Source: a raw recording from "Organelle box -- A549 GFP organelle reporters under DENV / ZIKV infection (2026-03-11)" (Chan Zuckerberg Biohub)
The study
Live A549 human lung adenocarcinoma cells, each well carrying one of six GFP-tagged organelle markers, were imaged in 3D every 6 h on a spinning-disk confocal, in two uninfected wells, one Dengue-virus well and one Zika-virus well per marker. The collection allows organelle reporters to be compared across these conditions.

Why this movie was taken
It is one uninfected control field (well B4) of many; it was not chosen for what it shows and may be uneventful. Left panel: GFP-tagged RPL36, a marker for ribosomes, as a maximum projection that may not span the cells' whole depth, reduced in size, gamma 0.7; the brightest parts can saturate. Right panel: label-free phase of the same field, one plane, reconstructed from brightfield. Scale 0.353 µm per pixel. Only 4 frames, at 0, 6, 12 and 18 h after the first; filming began a few hours after virus was added to the infected wells. Cells can move, divide or detach unseen between frames. Contrast is fixed; bleaching, drift and focus are uncorrected. Machine-predicted nucleus and membrane channels are not shown.

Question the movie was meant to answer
In uninfected cells, how is the RPL36 signal distributed, and do it, the cells' shape or the field's coverage change over 18 h?

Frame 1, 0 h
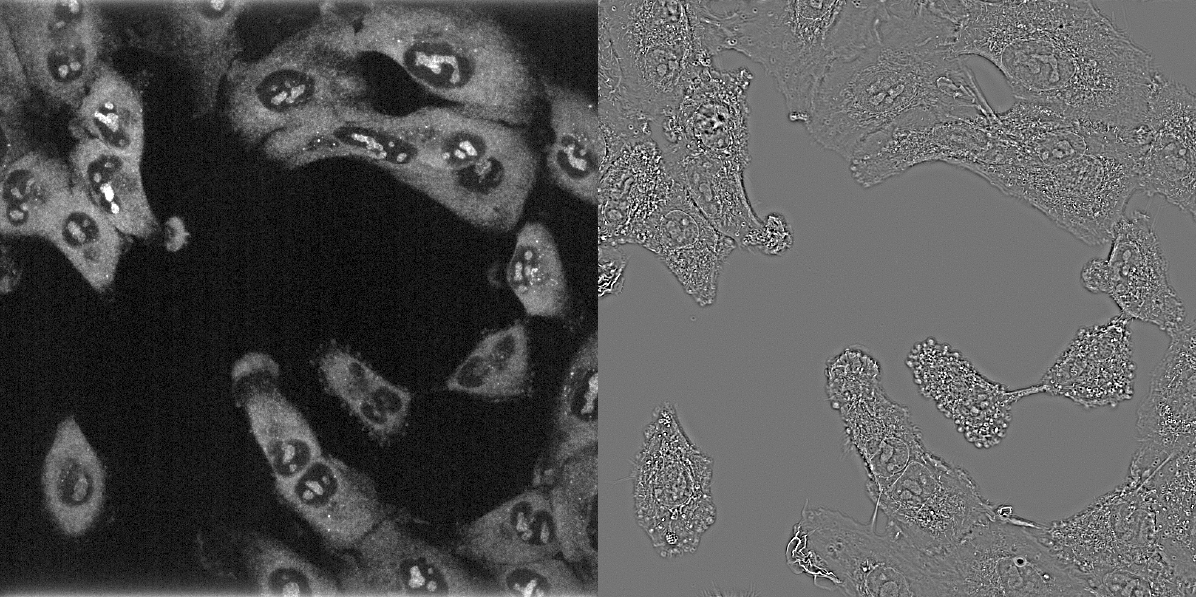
These A549 cells, an epithelial-like lung adenocarcinoma line, carry a GFP tag on RPL36, a protein of the large (60S) ribosomal subunit. In growing human cells generally, ribosomal proteins are made in the cytoplasm, imported into the nucleus, built onto ribosomal RNA in the nucleolus and exported within the new subunit (PMC1885954). The tag therefore reports both the assembly site and the finished pool, plus any unincorporated protein. Flaviviruses depend on host ribosome production (PMC10128003), so this uninfected well shows what RPL36 and the cells do over 18 h without virus.

At this first time point most cells show the pattern expected of active ribosome production: one to several bright, often irregular nucleoli in a dark nucleoplasm, surrounded by a diffuse cytoplasmic pool. Three cells exposed in the open space are exceptions, with nucleoli no brighter than their cytoplasm. Nucleolar number and brightness differ between neighbours, and the brightest are partly saturated, so small differences there mean little.

The culture is subconfluent, with spread cells joined in patches around a large open area, a little over a third of the field. Two of the dim-nucleolus cells are linked by a thin strand and have knobbly, bleb-like edges and coarse granular texture; they may be contracting, stressed or recently divided, and one frame cannot tell. The third, isolated at lower left, has a single nucleus. I see no clear mitotic figure.

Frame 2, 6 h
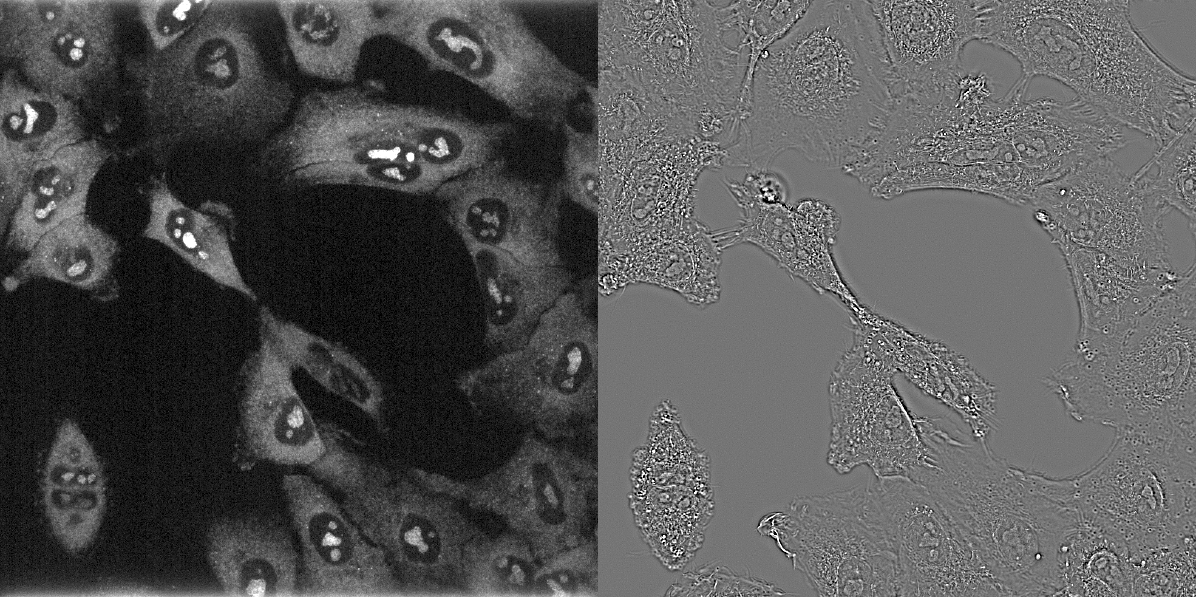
The uninfected cells are rearranging and spreading into the open space, cutting the bare area from a little over a third to about a quarter of the field, while most keep the same RPL36 layout. There is no sign that ribosome assembly has stopped. A cell with four bright nucleoli now lies outside the left patch, drawn into a spindle with a ruffled edge and a thin tail-like contact to a neighbour. It probably migrated from that patch, where a cell with bright nucleoli in the same small-small-large-medium order sat before.

The isolated lower-left cell has very probably divided its nucleus. Where one nucleus lay, two flattened nuclei now face each other across a narrow band of cytoplasm, each with its own envelope in phase. The upper one already has RPL36-rich nucleoli. The lower one's nucleoli are visible in phase but dim for RPL36, perhaps still refilling or outside the projected depth. Whether the cytoplasm has split as well is unclear.

The two bleb-edged cells are no longer seen in that form. A smoother, elongated cell with dim nucleoli near one's position may be that cell respread, which would favour a reversible contraction over death. Cells on the right look flatter, and the gap is now bridged but not closed.

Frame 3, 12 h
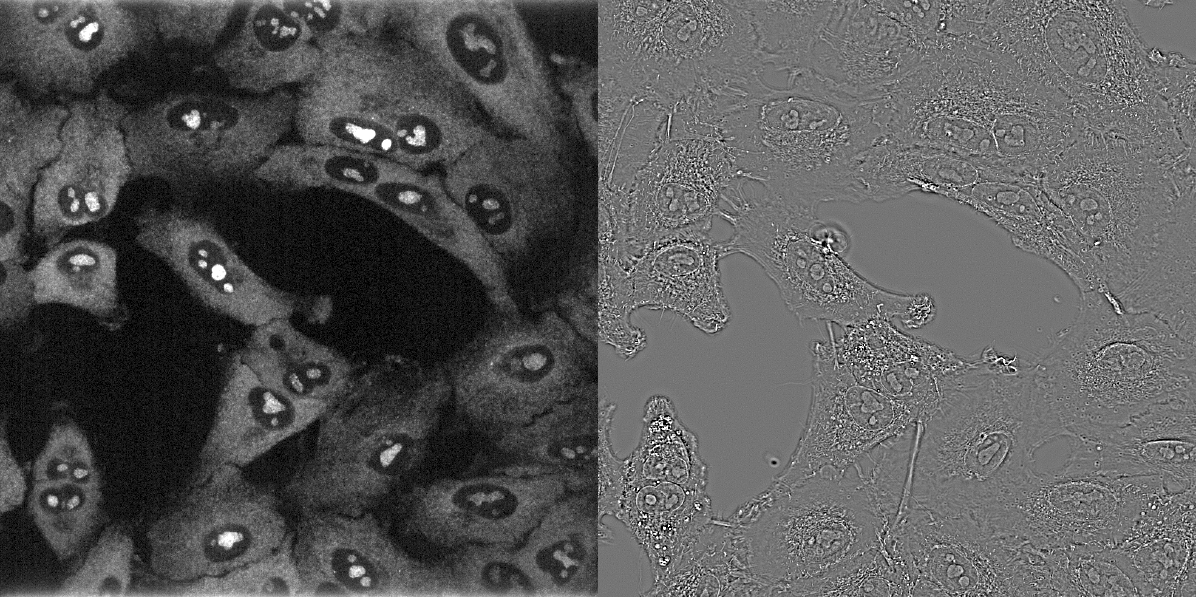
The uninfected cells keep spreading and have narrowed the open space to roughly an eighth of the field, while RPL36 still marks bright nucleoli, dark nucleoplasm and diffuse cytoplasm. The spindle cell bridging the gap is recognisable by its four nucleoli, whose arrangement is nearly unchanged. Since nucleoli disassemble in mitosis (PMC4032110), it very probably has not divided. Its body has broadened and its thin tail has become a wide junction with the neighbour below, as expected if it gained adhesions and flattened, though it still extends a ruffled protrusion into the gap.

That neighbour is probably the elongated dim-nucleolus cell of 6 h. It has shortened, keeps a dark vacuole-like body, and its nucleoli now shine about twice as strongly for RPL36. It may be restoring its nucleolar pool, though flattening could also bring nucleoli into the projected depth.

The lower-left pair of nuclei is still paired, and both now hold bright nucleoli. A thin, faint dark seam appears in the cytoplasm beside them, which hints at a border between two daughters rather than one binucleate cell. At the upper edge of the gap, where one nucleus lay along the margin at 6 h, a long, thin body with two nuclei now lines it; the interval is too long to trace the second nucleus.

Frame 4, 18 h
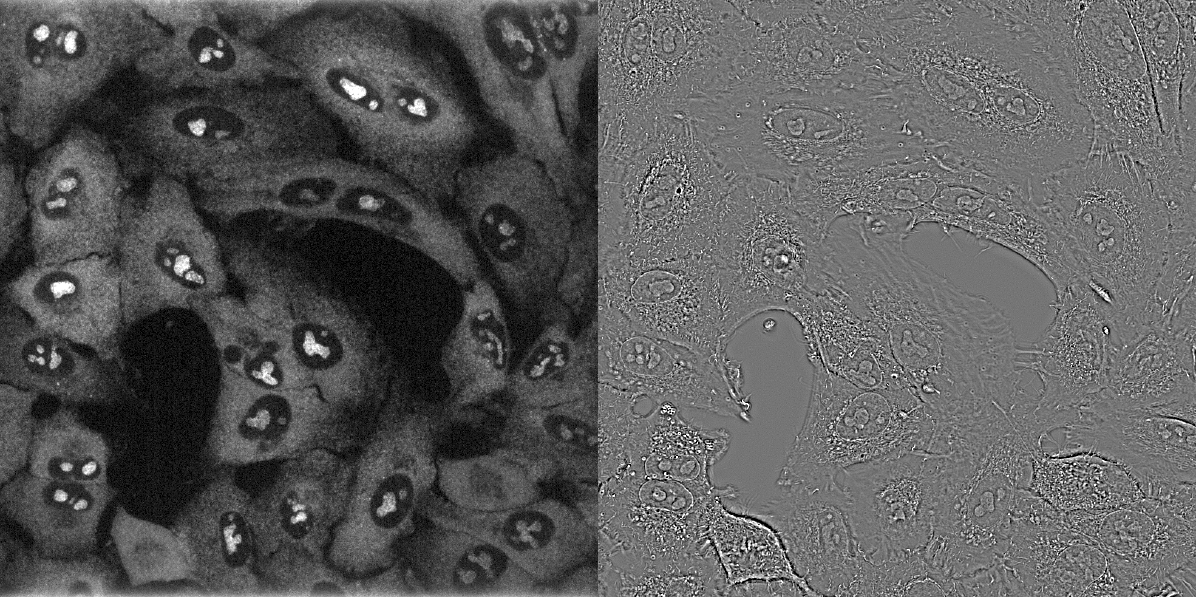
The uninfected cells have almost closed the opening, leaving two smaller spaces that together make up about a twentieth of the field. Much of the new cover is one cell's very thin lamella, dim for RPL36 because little cytoplasm lies there; its long parallel streaks in phase are probably actin bundles. I cannot trace where this cell came from.

The four-nucleoli spindle cell has very probably pulled in its gap-side protrusion and rejoined the left patch. Its nucleoli keep their order, but the larger ones look more irregular. Beside it, the vacuole-bearing cell's nucleoli have brightened again to about twice their 12 h level, so its low RPL36 signal was not permanent.

The lower-left nuclei are now separated at the flanks by a clearer dark seam, and the upper half is brighter for RPL36 than the lower. That favours two daughter cells pressed together over one binucleate cell.

Along the bottom, two coarse, sharply edged cells lack nucleoli. Their RPL36 dims only in a ragged central zone, and phase shows short bar-like bodies there instead of a nuclear outline. Early mitosis is the best reading, because the envelope breaks down and chromosomes condense into rods then (PMC7408173). In another field of this well, a similar cell was followed six hours later by two side-by-side nuclei. Neither cell has rounded fully and chromosomes are not labelled, so stress is not excluded.

Elsewhere the RPL36 pattern persists, so over 18 h shape and coverage changed far more than ribosomal distribution.

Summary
These uninfected A549 cells keep RPL36-GFP in two main places: nucleoli, where large ribosomal subunits are assembled, and cytoplasm, where finished subunits work. The nucleoplasm between them stays dark, consistent with little RPL36 accumulating in transit; in HeLa cells, unassembled ribosomal proteins are degraded there (PMC1885954). Unincorporated tagged protein may add to any pool.

At 0 h the cells formed patches around a large opening, and a few were compact and bleb-edged with dim nucleoli. By 6 h spindle-shaped and spreading cells bridged it, and the isolated lower-left cell showed two nuclei in place of one. By 12 h the four-nucleolus bridging cell had broadened, and a dim neighbour's nucleoli had begun to brighten. By 18 h the bridging cell had very probably rejoined the left patch, and a thin lamella with actin-like streaks covered much of the former opening, leaving two smaller spaces. Migration and flattening visibly contribute to the closure. Division very probably occurred at lower left, and two bottom cells look early-mitotic at 18 h; entry from outside the field may add, but six-hour gaps hide it. No frame shows a clear death.

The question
The movie answers this clearly for pattern and coverage, and partly for amount and cause. All four frames show RPL36 in bright nucleoli and diffuse cytoplasm around a dark nucleoplasm; the main exceptions are cells with dim nucleoli at 0 and 6 h and two bottom cells at 18 h. Shape and coverage changed much more: bare area fell from about 36% of the field to 26%, 13% and 4% at successive frames. Nucleoli became brighter relative to cytoplasm, from about 2 to 3 times, with a similar trend in three other uninfected fields. Saturation, focus and thinning of spread cells prevent reading this as more ribosome production. One field cannot represent all uninfected cells.

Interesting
1. The lower-left cell has one nucleus at 0 h and two with mirrored nucleoli from 6 h onward. A seam between them is faint at 12 h and clearer at 18 h. This is very probably division with daughters staying pressed together; completed cytokinesis is less certain. Imaging every 10 minutes with DNA and membrane labels would test it.

2. The two strand-linked, bleb-edged cells at 0 h have dim nucleoli. One probably respread, stayed dim at 6 h, then brightened about fourfold by 18 h. That suggests reversible stress or slow recovery after division; a change in depth could contribute. Confidence is low to moderate. A midbody marker, a cell-cycle reporter, a caspase dye and full-depth stacks would separate these.

3. Two bottom cells at 18 h lack nucleoli and a clear nuclear outline. Early mitosis is favoured with moderate confidence, over stress or nucleoli outside the projected depth. DNA, fibrillarin and phospho-histone H3 staining would distinguish them. This matters because similar cells in infected wells could be mistaken for a viral effect.

